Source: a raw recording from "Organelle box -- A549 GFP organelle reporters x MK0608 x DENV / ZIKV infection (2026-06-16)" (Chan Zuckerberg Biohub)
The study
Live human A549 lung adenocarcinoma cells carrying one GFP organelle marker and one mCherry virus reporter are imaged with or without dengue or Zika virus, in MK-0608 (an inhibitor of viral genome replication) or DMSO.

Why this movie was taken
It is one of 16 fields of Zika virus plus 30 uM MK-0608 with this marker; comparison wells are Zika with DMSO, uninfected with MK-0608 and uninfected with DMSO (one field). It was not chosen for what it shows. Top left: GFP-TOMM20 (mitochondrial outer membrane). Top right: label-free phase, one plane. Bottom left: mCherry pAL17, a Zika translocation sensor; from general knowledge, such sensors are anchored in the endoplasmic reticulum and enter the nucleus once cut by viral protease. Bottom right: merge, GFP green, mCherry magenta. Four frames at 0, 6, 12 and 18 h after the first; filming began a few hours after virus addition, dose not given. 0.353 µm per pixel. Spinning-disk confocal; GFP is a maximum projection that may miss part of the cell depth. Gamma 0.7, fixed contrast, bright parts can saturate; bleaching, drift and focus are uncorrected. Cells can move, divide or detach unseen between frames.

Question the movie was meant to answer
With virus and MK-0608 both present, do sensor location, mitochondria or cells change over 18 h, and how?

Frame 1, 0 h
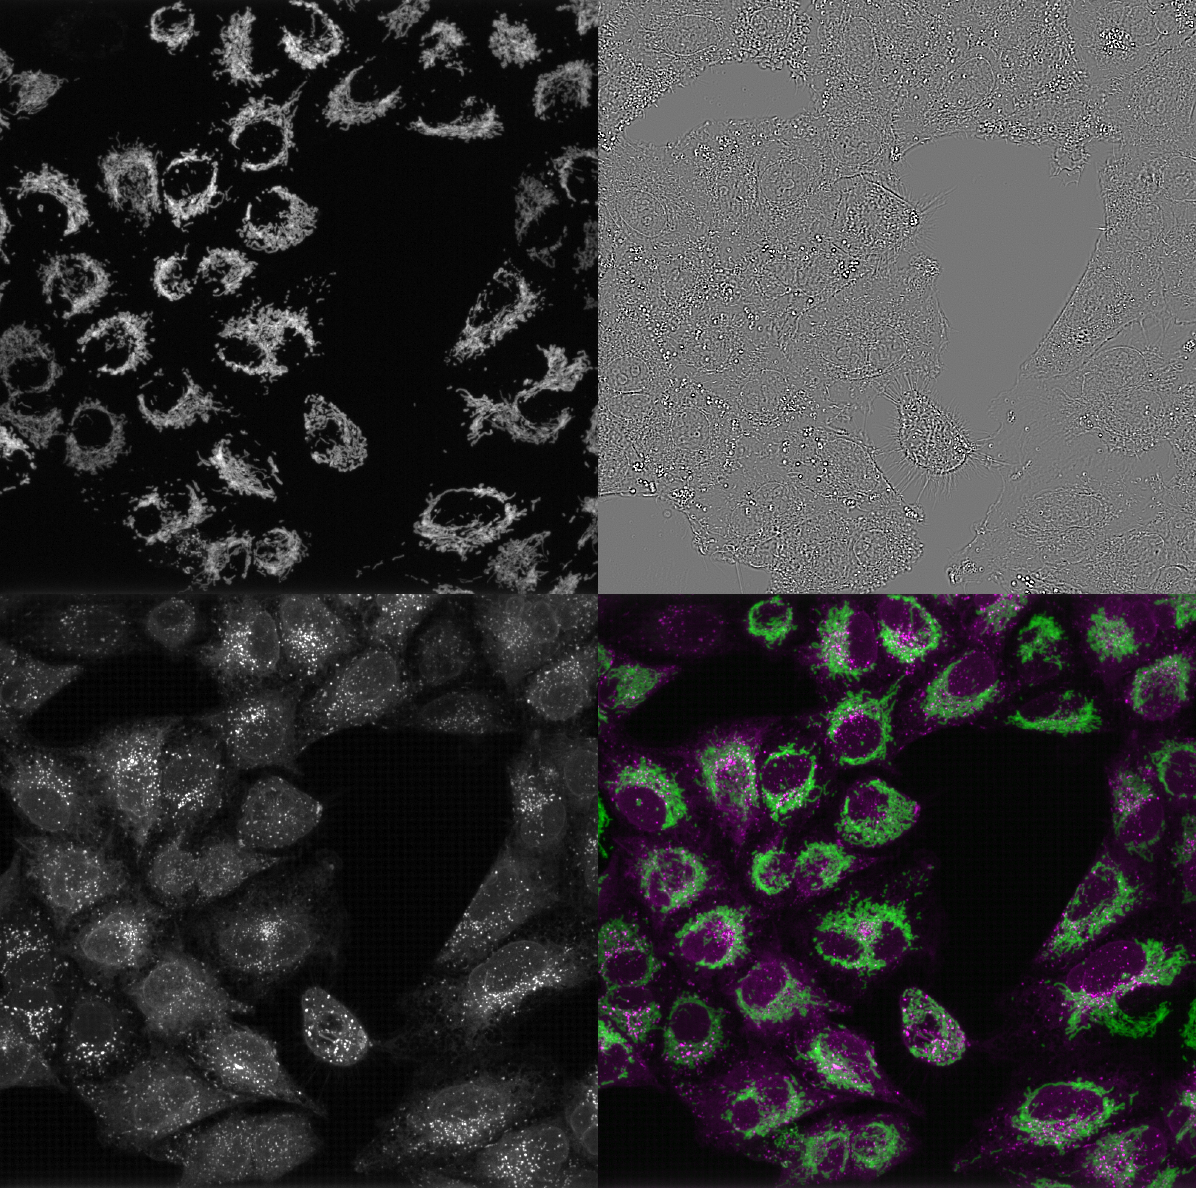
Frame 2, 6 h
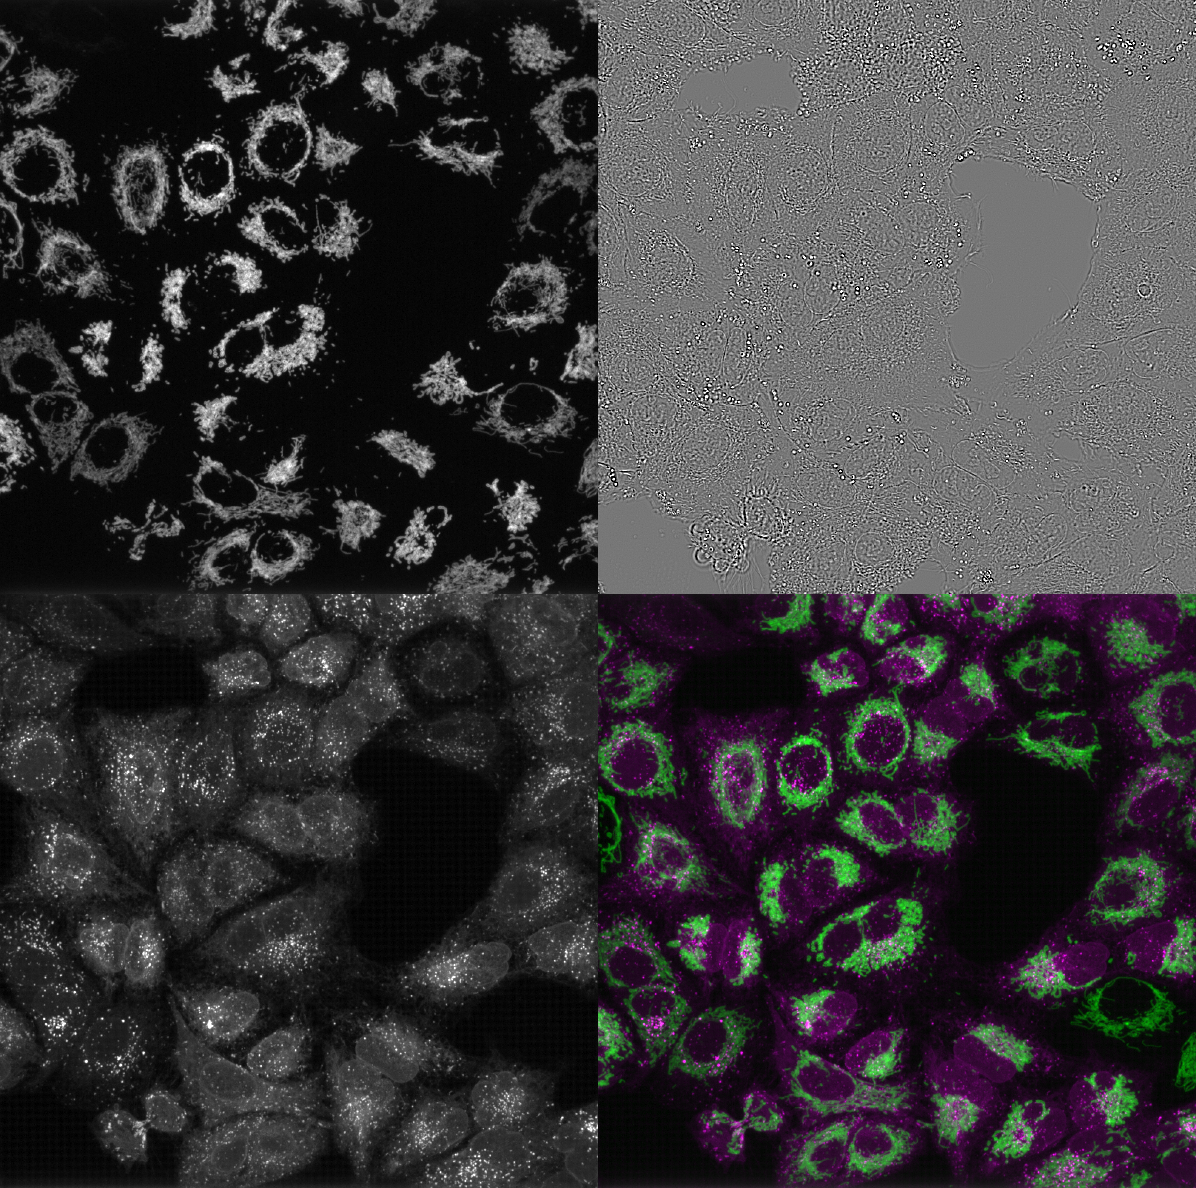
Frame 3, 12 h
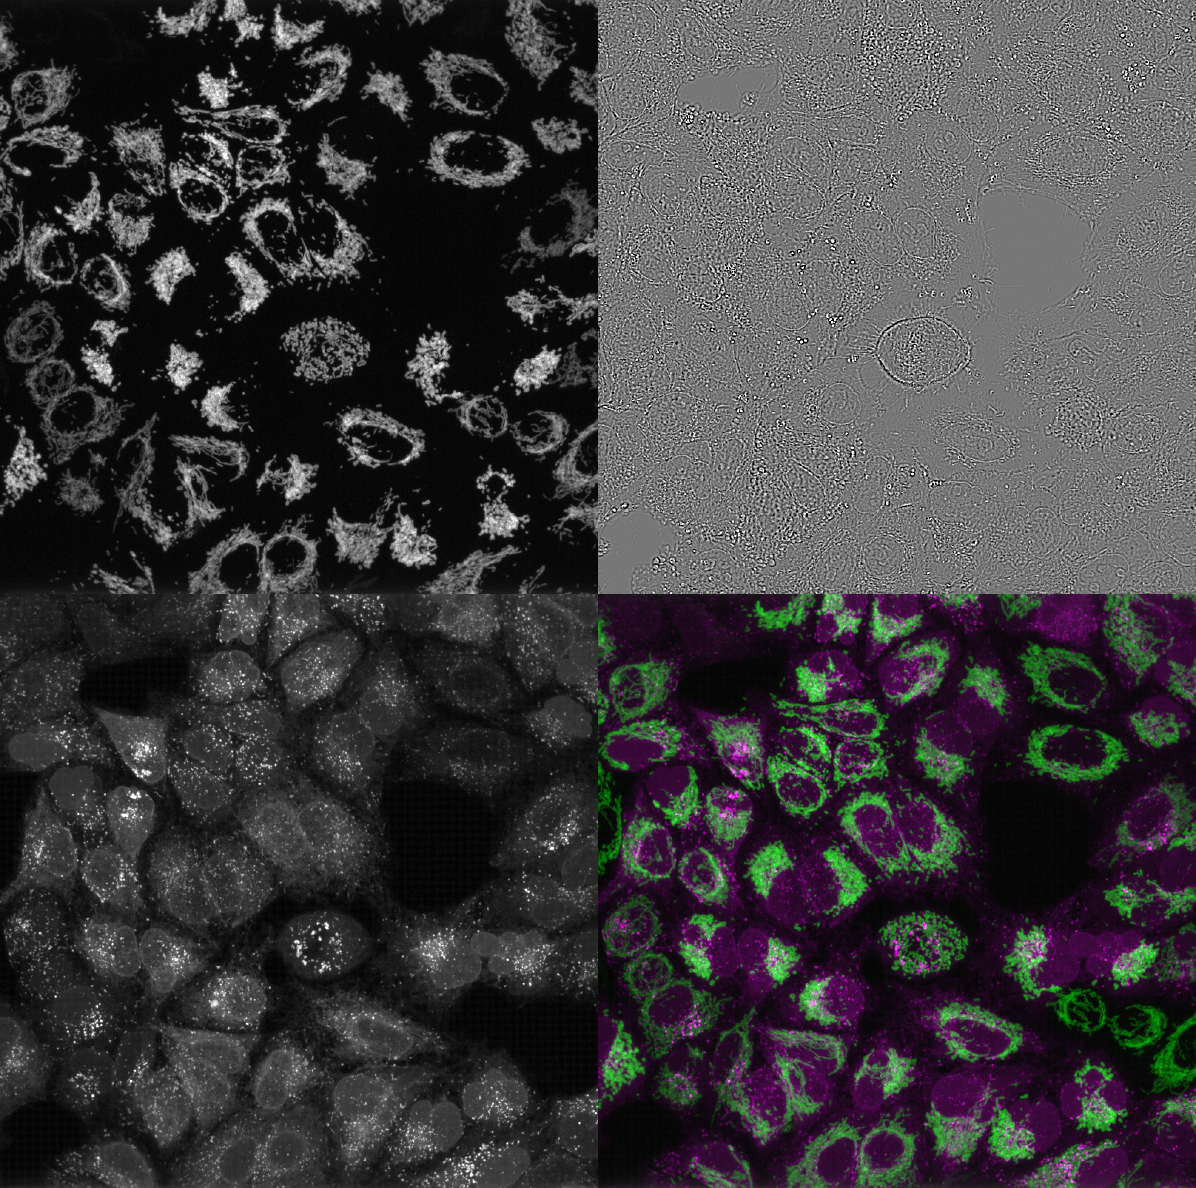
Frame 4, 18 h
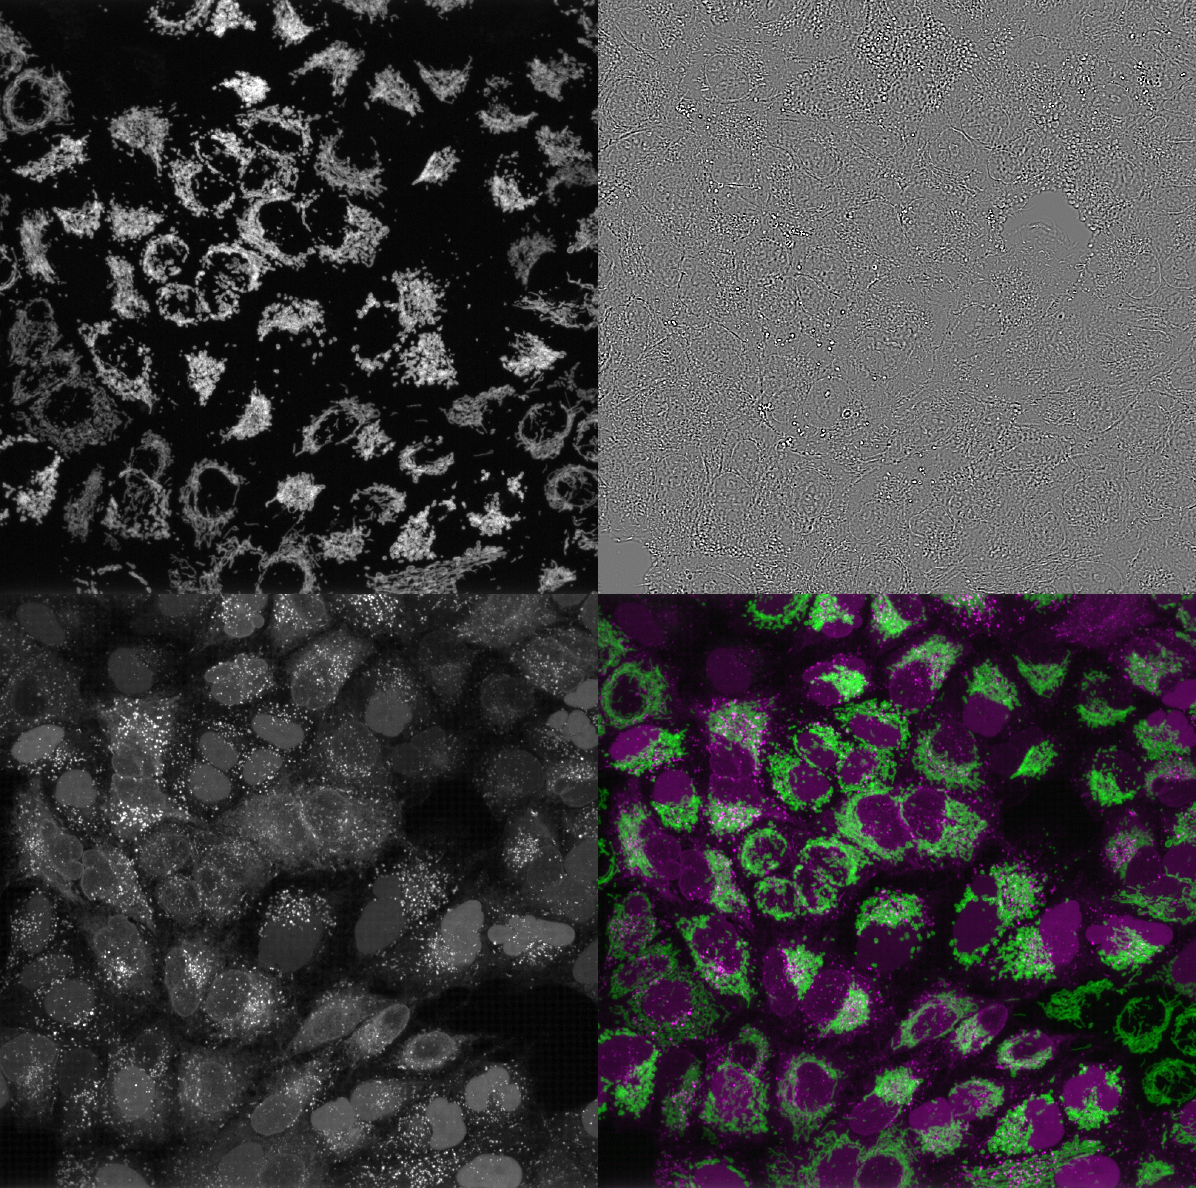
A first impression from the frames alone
Four touching cells change sensor and mitochondria together while the adjacent pair does not. At 12 h these four cells have darker nuclei and long, fine mitochondria; at 18 h all four have sensor-filled nuclei, dim cytoplasm and short, bead-like mitochondria. The pair touching them keeps cytoplasmic sensor. Shared behaviour inside a cluster with a sharp boundary suggests a common history: sisters inheriting viral RNA, protease or a similar drug-activating capacity, or direct spread between contacts. All of these are inferences, and one cluster among about 33 positive nuclei could arise by chance.

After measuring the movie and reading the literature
Sister cells tend to share Zika sensor fate
Four touching cells that switched on a Zika sensor together look like two pairs of newborn sisters, and in four fields of one drug-treated well 23 of 26 inferred sister pairs shared the sensor state, against about 14 expected by chance.

Two limits come first. Sister pairs were inferred by eye from frames 6 h apart, unblinded, and all infected, drug-treated fields come from one well. Nothing here tests mechanism.

The sensor change is real. Between 12 and 18 h four of four touching cells moved the Zika sensor into the nucleus: the nuclear/cytoplasmic ratio rose from 1.1-1.4 to 2.4-3.5, with nuclei brighter and cytoplasm dimmer, while the adjoining pair stayed at 1.0-1.2. In an uninfected field on the same drug 2 of 57 cells passed the 1.5 cut-off, one a probable measuring failure. Projection, focus or bleaching would not drive nucleus and cytoplasm in opposite directions in these cells only. The 'darker nuclei' at 12 h mostly reflect less sensor.

The mitochondrial half is not established. Networks look shorter in the quartet, but length does not follow sensor state in this field (r = 0.04), the measure is noisy, and the long 12 h form coincides with recent division.

Earlier frames suggest what the four share. At 6 h their place holds two large sensor-negative cells, and at 12 h four smaller ones; the adjoining negative pair appears to come from one cell, and a neighbouring newborn foursome is wholly negative. The 'sharp boundary' is plausibly between families.

The cluster alone proves little: 74% of label shuffles contain a comparable all-positive group. Pairs are more telling. In four fields 23 of 26 inferred sister pairs agreed (12 positive, 11 negative) against 14.0 expected (p = 0.0006). This survives cut-offs from 1.3 to 2.0, removal of the quartet (21/24) and strict pruning (15/18, p = 0.009). The other three fields give 13/15 (p = 0.013), but p = 0.06 at the lowest cut-off. Nearest non-sisters agreed in 27 of 44, no better than shuffles. Against all close non-sisters (89/135) the advantage depends on cut-off (p = 0.17 to 0.001). Nine uninfected pairs show that the binary state is not a shape effect, but leave the finer likeness of ratios uninterpretable. The DMSO field was too positive, with too few clear divisions, to test.

Shared ancestry is therefore the best explanation (about 65%). Contact spread is not needed but is not excluded. Division alone is not the trigger, since 11 pairs stayed negative. Whether viral material, host permissiveness or drug activation is shared is unknown.

No paper accompanies the record. Correlated fates of A549 sisters are known for a toxin, and the sensor principle for dengue; ten searches found no report of sister-matched flavivirus sensor switching. It is a new case of a known kind. Next: blinded tracking every 10 minutes in several wells, including DMSO.

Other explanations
1. Chance for this quartet: about 20%. FOR: 26 of 61 nuclei positive and 74% of shuffles hold such a group. AGAINST: sister concordance in 23 of 26 pairs.
2. Contact or local spread: about 10%. FOR: close-neighbour label concordance is raised in some fields (D5_12 p = 0.03-0.06, D5_2 p = 0.01-0.03), but sisters are included there. AGAINST: nearest non-sisters 27/44, p = 0.22. Sisters are on average closer than those neighbours (46 against 58 px in D5_12), so distance is not fully removed.
3. Similar cell shape or sensor level in sisters: under 10% for the binary state. AGAINST: only 2 of 18 cells in nine uninfected sister pairs exceeded 1.5; expression matching leaves the effect. FOR: the continuous N/C likeness cannot be interpreted, because the uninfected control gave |difference in log| 0.41 against 0.33 (p = 0.73), dominated by the 6.45 outlier, while the other eight uninfected pairs look alike.
4. Division alone triggers switching: under 5%. AGAINST: 11 of 26 pairs stayed both negative, including the four newborn cells beside the quartet.
5. Observer bias in pairing: about 15% that it creates most of the 23/26. FOR: unblinded. AGAINST: adding two ambiguous pairs gives 25/28.
6. Projection, bleaching, focus, display: under 3% for the switch; nucleus rises while cytoplasm falls in the same cells and the adjacent pair does not change. Maximum projection can, however, alter apparent mitochondrial length and overlap.

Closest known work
NEAREST FOR THE IDEA: PMC6039982 (opened, passages): tracked A549 sister cells tend to die by the same mode under yessotoxin. Same cell line and same inherited-response idea; toxin, not virus. 
NEAREST FOR THE METHOD: PMC9640912 (opened, passages): ER-anchored NLS reporter cut by flavivirus protease, filmed live in dengue-infected U2OS, translocation from about 8 h. Same sensor principle; no sister analysis in the passages returned, no MK-0608. 
PMC11209313 (opened, passages): hepatitis delta-like agents pass to daughters and form positive clusters; different agent, fixed cells over days. 
PMC7785723 (opened, passages): Zika fragments mitochondria in neural stem cells and SNB-19 at 24 h; no drug, no sisters. 
PMC5676043 (not opened, abstract): host proteins correlate with HSV-1 gene-expression success. 
LEFT AS NEW: concordant sensor state in inferred sisters during Zika infection with a replication inhibitor, in one well.

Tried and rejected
- Neighbour clustering: weak and inconsistent; D5_13 and the uninfected field show none, and continuous Moran's I at 75 px is not significant in any field. 
- Mitochondrial length as partner of sensor state: none in the main field. 
- Continuous sister likeness (0.28 against 0.54 for shuffles): dropped as evidence, because the uninfected control was inconclusive. 
- Expression as explanation: did not remove the effect. Its D5_9 correlation returned nan and is not used. 
- Correction: my first report called an excluded D5_13 pair (425,160 and 490,165) discordant from its look. Adding it and the D5_9 pair raised the measured count from 23/26 to 25/28, so both were scored concordant; the eye and the measure disagree for one. 
- The 'clone-collapsed 20/23' line printed in a check was typed, not computed; replaced by the computed 15/18 of a check. 
- The 1.5 cut-off was chosen after seeing the uninfected distribution, before scoring pairs.

